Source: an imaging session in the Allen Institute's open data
# A motor cortex neuron that fired most when it earned nothing

For twenty minutes, one neuron in the motor cortex of a mouse controlled the animal's water. Whenever the cell became active during a trial, a spout moved toward the mouth. Such a cell usually becomes more active within tens of trials. This one did not. It had been busy while the mouse rested, it was mostly quiet during trials, and it came back to life a few seconds after about half of the drinks, when its activity only delayed the next chance of water.

The cells around it suggest why. They hardly distinguished a running trial from the pause after a failed one. What they followed was whether the mouse was still waiting for water or had just got it. The conditioned cell leaned toward the second of these states, and the task needed it in the first.

## The circuit and the task

The recording comes from primary motor cortex, 125 µm deep, in the upper part of layer 2/3. Excitatory cells in this layer combine sensory and thalamic input, excite one another, and feed the deeper cells that send commands out of the cortex. In this head-fixed male mouse, nearly a year old, they carried the slow calcium indicator GCaMP6s, which brightens for a second or so after a burst of spikes. The experimenter picked 27 cells. They were imaged about 19 times a second, for four minutes of rest and then for 80 trials.

Each trial began with the spout withdrawing and a tone. The spout then stepped forward whenever the conditioned cell's fluorescence passed a threshold. If it covered 6 mm within ten seconds, a lick released water. Otherwise the trial was a miss. After water, the spout stayed at the mouth until the next trial, which could not start until the conditioned cell was quiet. Licks registered only when they touched the spout, and other movements are unknown, so "rest" means simply that no task was running.

Activity is given below as percent above a cell's baseline fluorescence, and "active" means more than 50% above it. The conditioned cell led the spout's steps by about 0.1 s, as expected of the cell in control. Timing differences under about 0.3 s are not resolved.

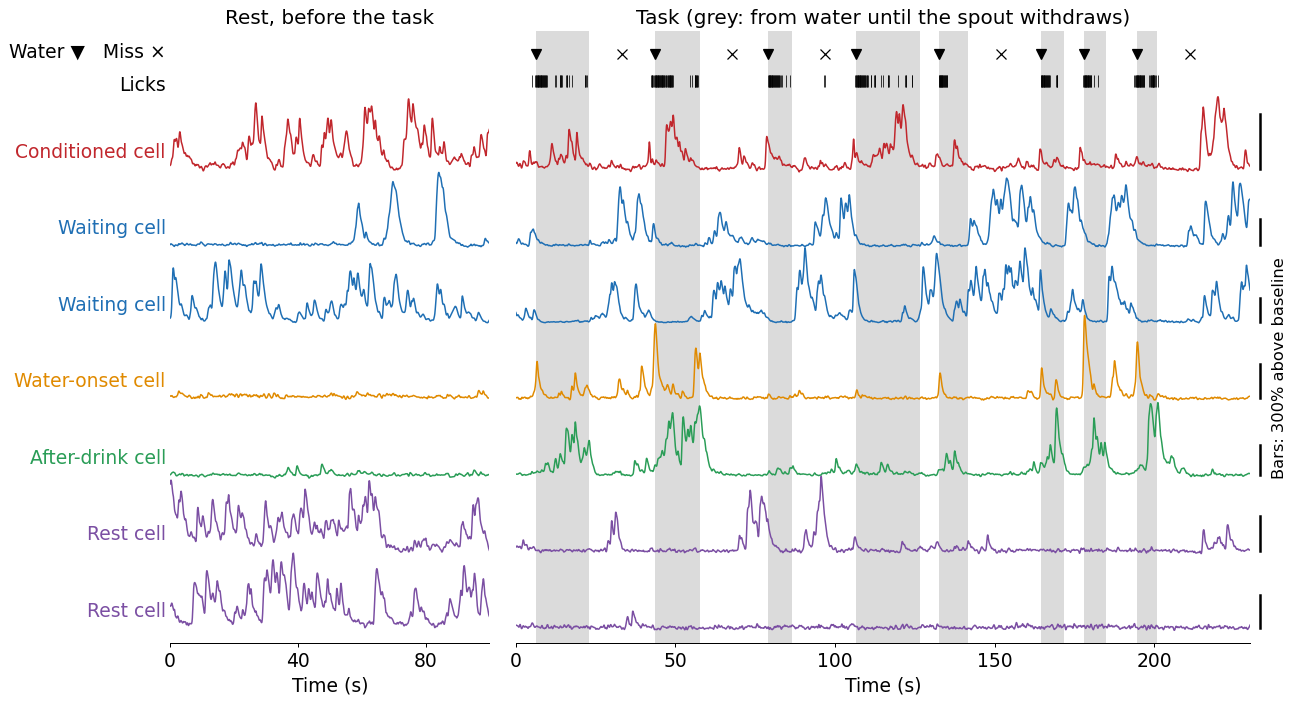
*Seven cells at rest and during part of the task. Each cell has the same vertical scale in both panels.*

The traces introduce the main types. Waiting cells are active until water arrives and then stop. A water-onset cell and an after-drink cell fill the gap that they leave. Rest cells are busy before the task and largely absent from it. These names describe behaviour in this session and do not imply distinct cell classes.

## 1. The conditioned cell preferred rest and the aftermath of a drink

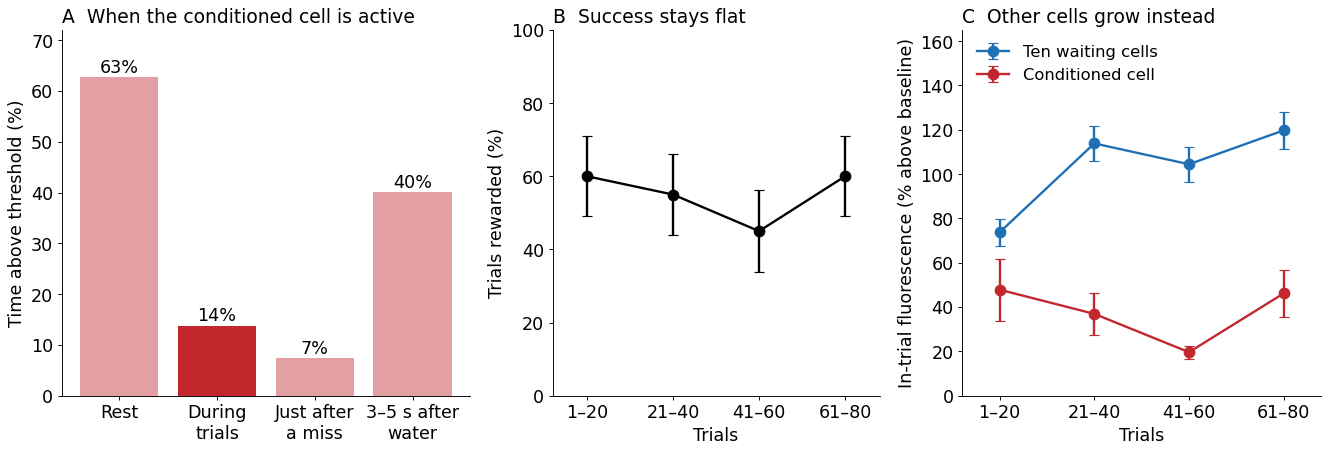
*A: time the conditioned cell spent above the threshold for moving the spout. B and C: success and activity across the session, with standard errors.*

The conditioned cell was above threshold for 63% of the rest period but only 14% of trial time. Thresholds in this task are normally set from resting activity, so it is the drop that matters. Three to five seconds after water, as the main bout of licking ended, the cell was above threshold 40% of the time. Just after a miss the figure was 7%, and at the same delay after bursts that won nothing it was 12%. Of all its above-threshold signal during the task, 20% fell inside trials and 69% fell between a reward and the next trial. That late activity held up the task for 106 s in total, and by more than a second after 17 of the 44 rewards.

The rules exaggerate this contrast, because a strong burst ends a trial but lengthens a pause. A fairer measure is how often the cell began a burst from a quiet state. It did so 9.7 times a minute at rest and 3.8 times a minute during trials (p = 0.002). Three to five seconds after water the rate was 8.0, although that rests on ten bursts and is only marginally above the trial rate (p = 0.06). The cell's resting activity, replayed through the task's rule, would have won roughly 70–80% of trials, against the 55% that it really won. The rest period holds only about 14 independent trials, so this comparison is suggestive.

When the cell did succeed, it usually needed just one burst. On a typical rewarded trial, seven of the nine steps came in the last 1.5 s. The tone did little to summon these bursts: they came 4.4 times a minute in the first 2.5 s and 3.5 times a minute later. One observation leaves room for some control. Bursts were rarer still in the pauses after misses, at 1.5 a minute, but there were only four of them.

A plausible explanation is that the cell receives its strongest input in some posture or state that the mouse adopts at rest and after drinking. Waiting for water would then remove the very input that the cell needs.

## 2. The conditioned cell did not learn, while the waiting cells grew

The cell won 12, 11, 9 and 12 trials in successive blocks of twenty. The median time to water was 5.3 s in the first half of the session and 4.6 s in the second, a difference well within chance. Its activity during trials had no trend (rank correlation with trial number, 0.00). In the 1.5 s before water, its signal actually shrank between halves, from 105% to 72%.

If anything increased, it did so at the wrong moment. Activity 3–6 s after water rose from 46% to 71%, and the median pause after a reward lengthened from 6.9 to 8.9 s. The rise in activity is weak evidence, since it is marginal between halves (p = 0.08) and does not show as a steady trend.

The ten waiting cells changed more clearly. Their activity during trials rose from 74% in the first twenty trials to 114% in the next twenty, and ended at 120%. Eight of the ten gained at least 30%. Nearly silent cells in the same field showed no comparable rise, which argues against a general brightening of the image. The extra activity did nothing for the spout, because waiting activity and the conditioned cell were essentially uncorrelated within trials.

This differs from the usual result. Across ten mice in this task, Daie and colleagues (2026, bioRxiv preprint, PMC12991118) found that conditioned cells increased their activity 2.2-fold by trial 40, while most other cells changed little. They also saw pauses lengthen as activity lingered after reward, but together with better performance. Here the longer pauses came without the benefit. One guess is that reward strengthened whatever reliably preceded it, which was the waiting pattern. Growing restlessness or fading thirst would fit as well: licks in the five seconds after water fell from 28 to 22 over the session.

## 3. Ten cells switched off at water and carried on after a miss

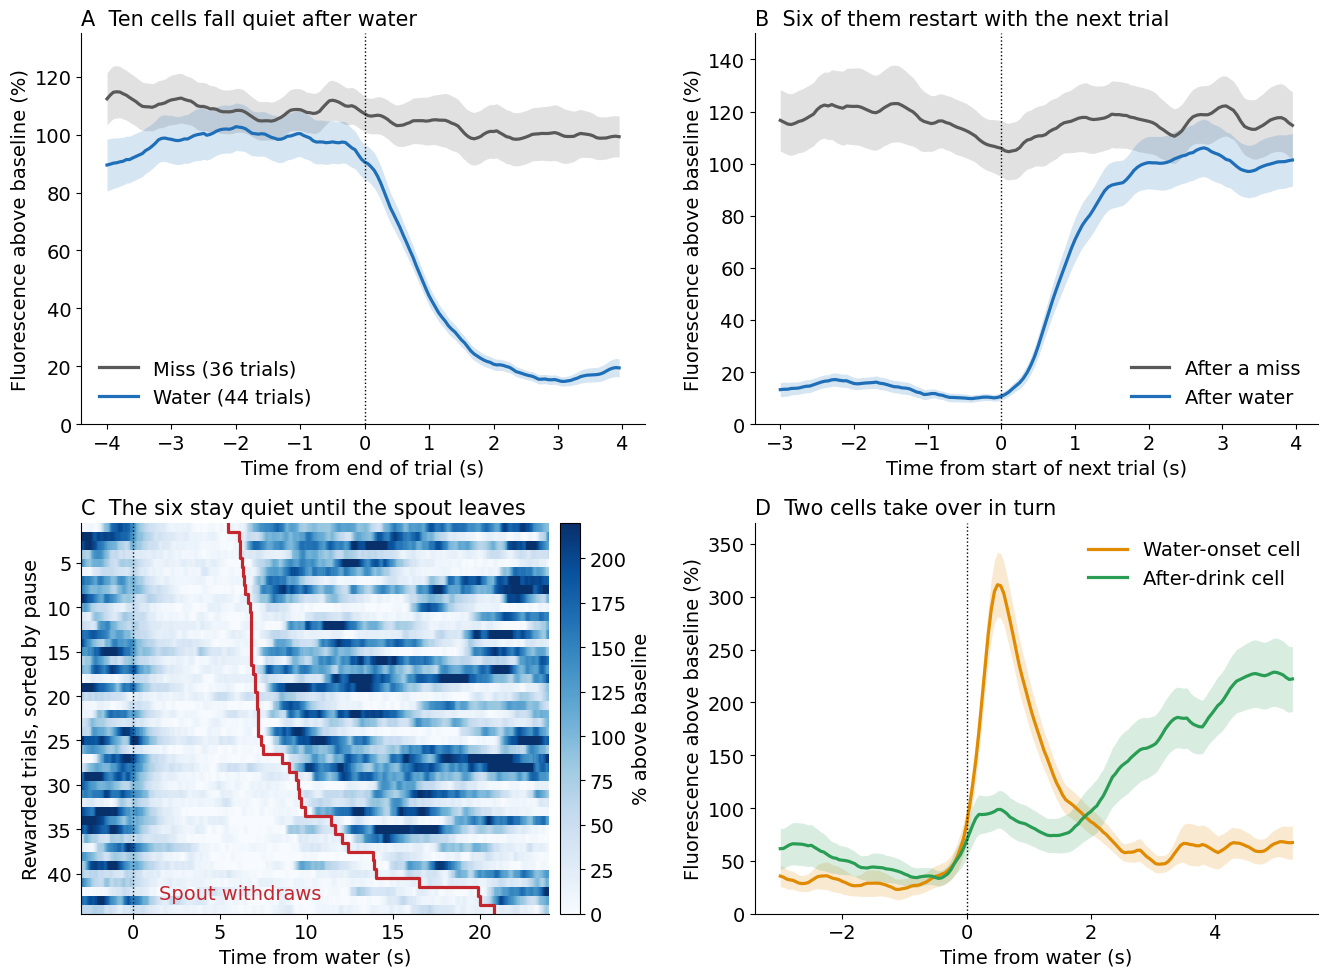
*A and B: group averages, with standard errors shaded. C: each row is one rewarded trial, and the red line marks the next withdrawal of the spout. D: the two cells most strongly recruited after water.*

Ten of the 27 cells were reliably less active after water than before it (each p < 0.01 against randomly shifted timing). Together they fell from 99% above baseline to 18%, and their average dropped on all 44 rewarded trials. Half of the fall was complete about 0.8 s after water. Given the slow indicator, their firing probably stopped abruptly, at about the time the spout arrived. Only three cells, including the conditioned one, showed a lasting increase.

When a trial ran out without water, the same ten cells carried on, at 108% before the deadline and 99% after it. No tone or spout movement marked the deadline, and the population showed little sign of tracking it. A readout of the 26 non-conditioned cells, trained on one half of the session and tested on the other, told waiting from the period after water with 91–93% accuracy. It told a failing trial from the pause that followed with 48–52% accuracy, which is chance.

These preferences were stable even as the responses grew. All ten cells dropped after water in both halves of the session. Across all 27 cells, preference for waiting or for the period after water correlated at 0.90 between halves.

Motor cortex is known to reflect outcomes. In monkeys, some motor and premotor neurons fire more after unrewarded trials, in a way that measured movements do not explain (Ramkumar and colleagues, 2016, PMC5001708). The cells here would produce a similar difference simply by continuing when water fails to come. Their mechanism is probably closer to action than to evaluation. Ten short bouts of licking that won no water, mostly with the spout just short of its goal, also lowered their activity, from 124% to 79%. A switch from whatever the mouse does while waiting to drinking could withdraw their excitation, recruit local inhibition, or both.

## 4. Six cells stayed off until the spout left

The waiting cells recovered in two ways. Four came back, wholly or partly, while the spout was still at the mouth. The other six stayed quiet until the next trial, although the main bout of licking lasted only about 3.2 s.

Because the pause after water ranged from 5 to 21 s, elapsed time can be separated from the spout's departure. Eight to ten seconds after water, the six cells stood at 105% on the 26 trials in which the spout had already gone. They stood at 18% on the 11 trials in which it was still there. Licking was not needed to keep them down: in stretches with no lick for at least two seconds, they remained at 13%.

When the spout withdrew, they rose from 12% to 94%, reaching halfway in about 0.8 s. They increased at 41 of 44 such trial starts. The same tone after a miss produced nothing, with 114% before it and 115% after. On eight occasions the cells were fairly low after a miss, though never as quiet as they usually were after water, and they recovered about as much as from any other lull. An average over all trials would make these cells look like responders to the tone, when they more probably respond to losing the spout.

Brain movement does not account for the switch. The tissue shifted by about 1 µm in depth after water, but at matched depth the six cells were still at least four times more active while waiting. Body movement remains a strong candidate for the real cause. Even at rest, the two strongest waiting cells followed small shifts in brain depth (correlations of 0.5 and 0.6 in size), as cells tied to posture or effort might. A spout within reach could hold the mouse in one posture and its departure release another. Because the conditioned cell itself set the length of each pause, a shared internal change could also contribute.

## 5. Two unusual cells divided the drink between them

One cell gave a sharp burst as water arrived, peaking at about 310% roughly 0.5 s after delivery. It responded clearly on 38 of 44 rewards, and its average response was the same in both halves of the session. Nearly silent cells rose by only about 9% around that moment, so the burst was not background glow from surrounding fibres.

Fresh water was not required. Brief licking rarely drove the cell, which responded to 9 of 63 unrewarded bouts of fewer than eight licks. But it responded to 7 of 10 longer unrewarded bouts, most of them returns to the spout after a drink. Its average rise on those ten, about 200%, nearly matched the 220% at a reward. The cell therefore probably follows the launch of vigorous licking. Water may still contribute: when the mouse began licking early, the peak stayed close to the water, and the burst faded while fast drinking continued.

A second cell climbed as the first faded, from 53% before water to 208% three to five seconds afterwards. It was the mirror image of the six slow-returning cells. It stayed high while the spout remained, and it fell at 42 of 44 withdrawals, on average from 248% to 56%. It was higher during licking but did not require it. Touch from a nearby spout, or the mouth movements that follow a drink, could supply such a sustained input.

Both cells were nearly idle at rest, active for just 4% and 8% of the time. A survey of spontaneous activity would have missed two of the strongest task signals in the sample.

## 6. Six cells that were busy at rest nearly vanished from the task

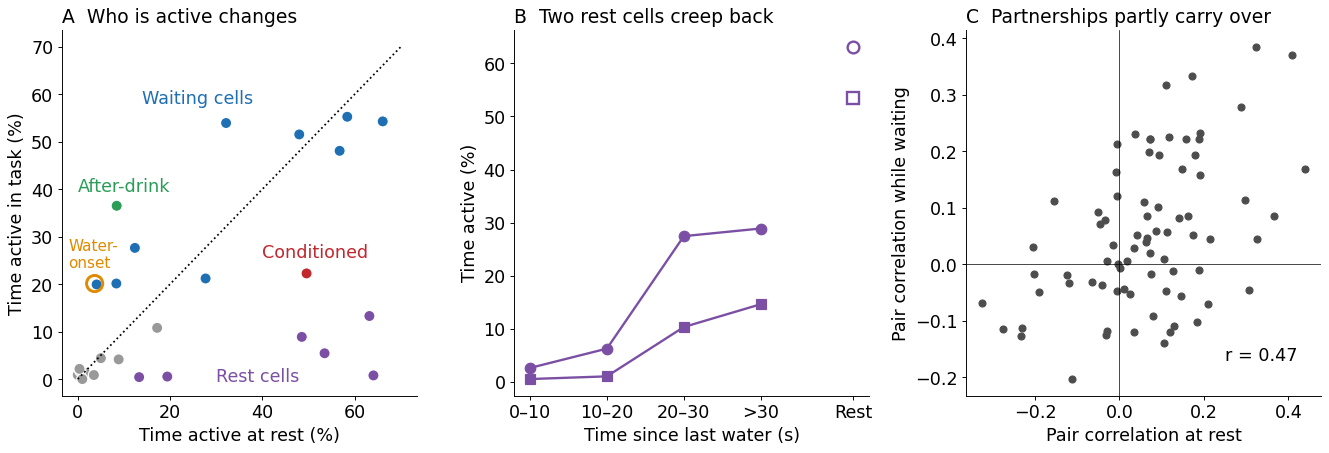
*A: each point is one cell. B: two rest cells during the task, with their resting levels as open symbols. C: each point is one pair of cells.*

Six cells, one of them also a weak waiting cell, were active at least four times as often at rest as in the task. On average they went from 44% of the time to 5%. The most extreme went from 64% to under 1%. The sample as a whole changed much less, from 25% to 18%, because five other cells more than doubled their active time.

Two of the rest cells crept back when water stopped coming. Within 20 s of a reward they were active for 4% and 1% of the time. Later in a dry spell they were active for 28% and 13% (both p < 0.001 against shifted timing). During runs of misses, part of the circuit thus moved back toward its resting pattern, perhaps as the mouse's engagement lapsed.

Loss of focus cannot explain all of this. Between rest and task the tissue slid about 3 µm sideways but less than 1 µm in depth, and three of the six cells still produced occasional transients of nearly full size. The other three never did, so an optical contribution is harder to exclude for them. Cells picked for being busy at rest would also be expected to look somewhat less busy later.

A change of behavioural state is the most probable mechanism. In layer 5 of mouse motor cortex, the passage from quiet wakefulness to movement suppresses some cells, by damping their voltage fluctuations, and excites others with the help of noradrenaline (Schiemann and colleagues, 2015, PMC4451462). The eight layer 2/3 cells in that study kept the same average firing rate, so extending the idea to these superficial cells is a guess.

This change may have cost the mouse a first attempt. Between rest and the imaged task it ran 21 trials for which no traces were saved, and it won one. The last settings before those trials name one of the rest cells as the controller. That cell was active for 19% of the rest period and 0.5% of the later task, and it is one of the three whose loss could be partly optical. It appears that the experimenter tried it and then switched, so both of the day's conditioned cells may have been cells that the task itself quietens.

## 7. Partnerships between cells outlasted the change of state

Although activity levels changed, the cells partly kept their partners. Among the 13 cells with appreciable activity in both conditions, pairs that fluctuated together at rest tended to do so while the mouse waited for water (r = 0.47 across 78 pairs, p < 0.001 against shuffled cell identities). This is about as well as the two halves of the short rest period agreed with each other (r = 0.48).

The waiting group was not created by that day's trials, although any earlier training could have shaped it. Its cells were active for 36% of rest and 47% of trial time. The six slow-returning cells were already weakly coupled at rest, with an average pair correlation of 0.14, compared with 0.10 during waiting and about 0.05 at most by chance. They were active in largely separate, irregular bouts, and stopped together when water arrived. Shared inputs or existing local connections probably set these groupings, and the task determined when each group could be active.

## What this session adds

In this one mouse, a small sample of upper layer 2/3 cells moved among three patterns: resting, waiting for water, and having the spout at the mouth. The conditioned cell was readily active in the first and third. The session cannot show that this mismatch caused the failure to learn, but it suggests a testable idea: a cell's activity while the animal waits may predict its trainability better than its activity at rest.

Two further cautions apply. The conditioned cell's signal often dipped too quickly for calcium while the spout was stepping, so a mechanical disturbance probably trimmed its useful bursts. The protocol also contained a period labelled for light stimulation after every trial, with no record of whether light was delivered. That period began more than two seconds after water, too late to cause the shutdown. It overlapped the rise of the after-drink cell and the conditioned cell, but the same period after misses brought no comparable rise.

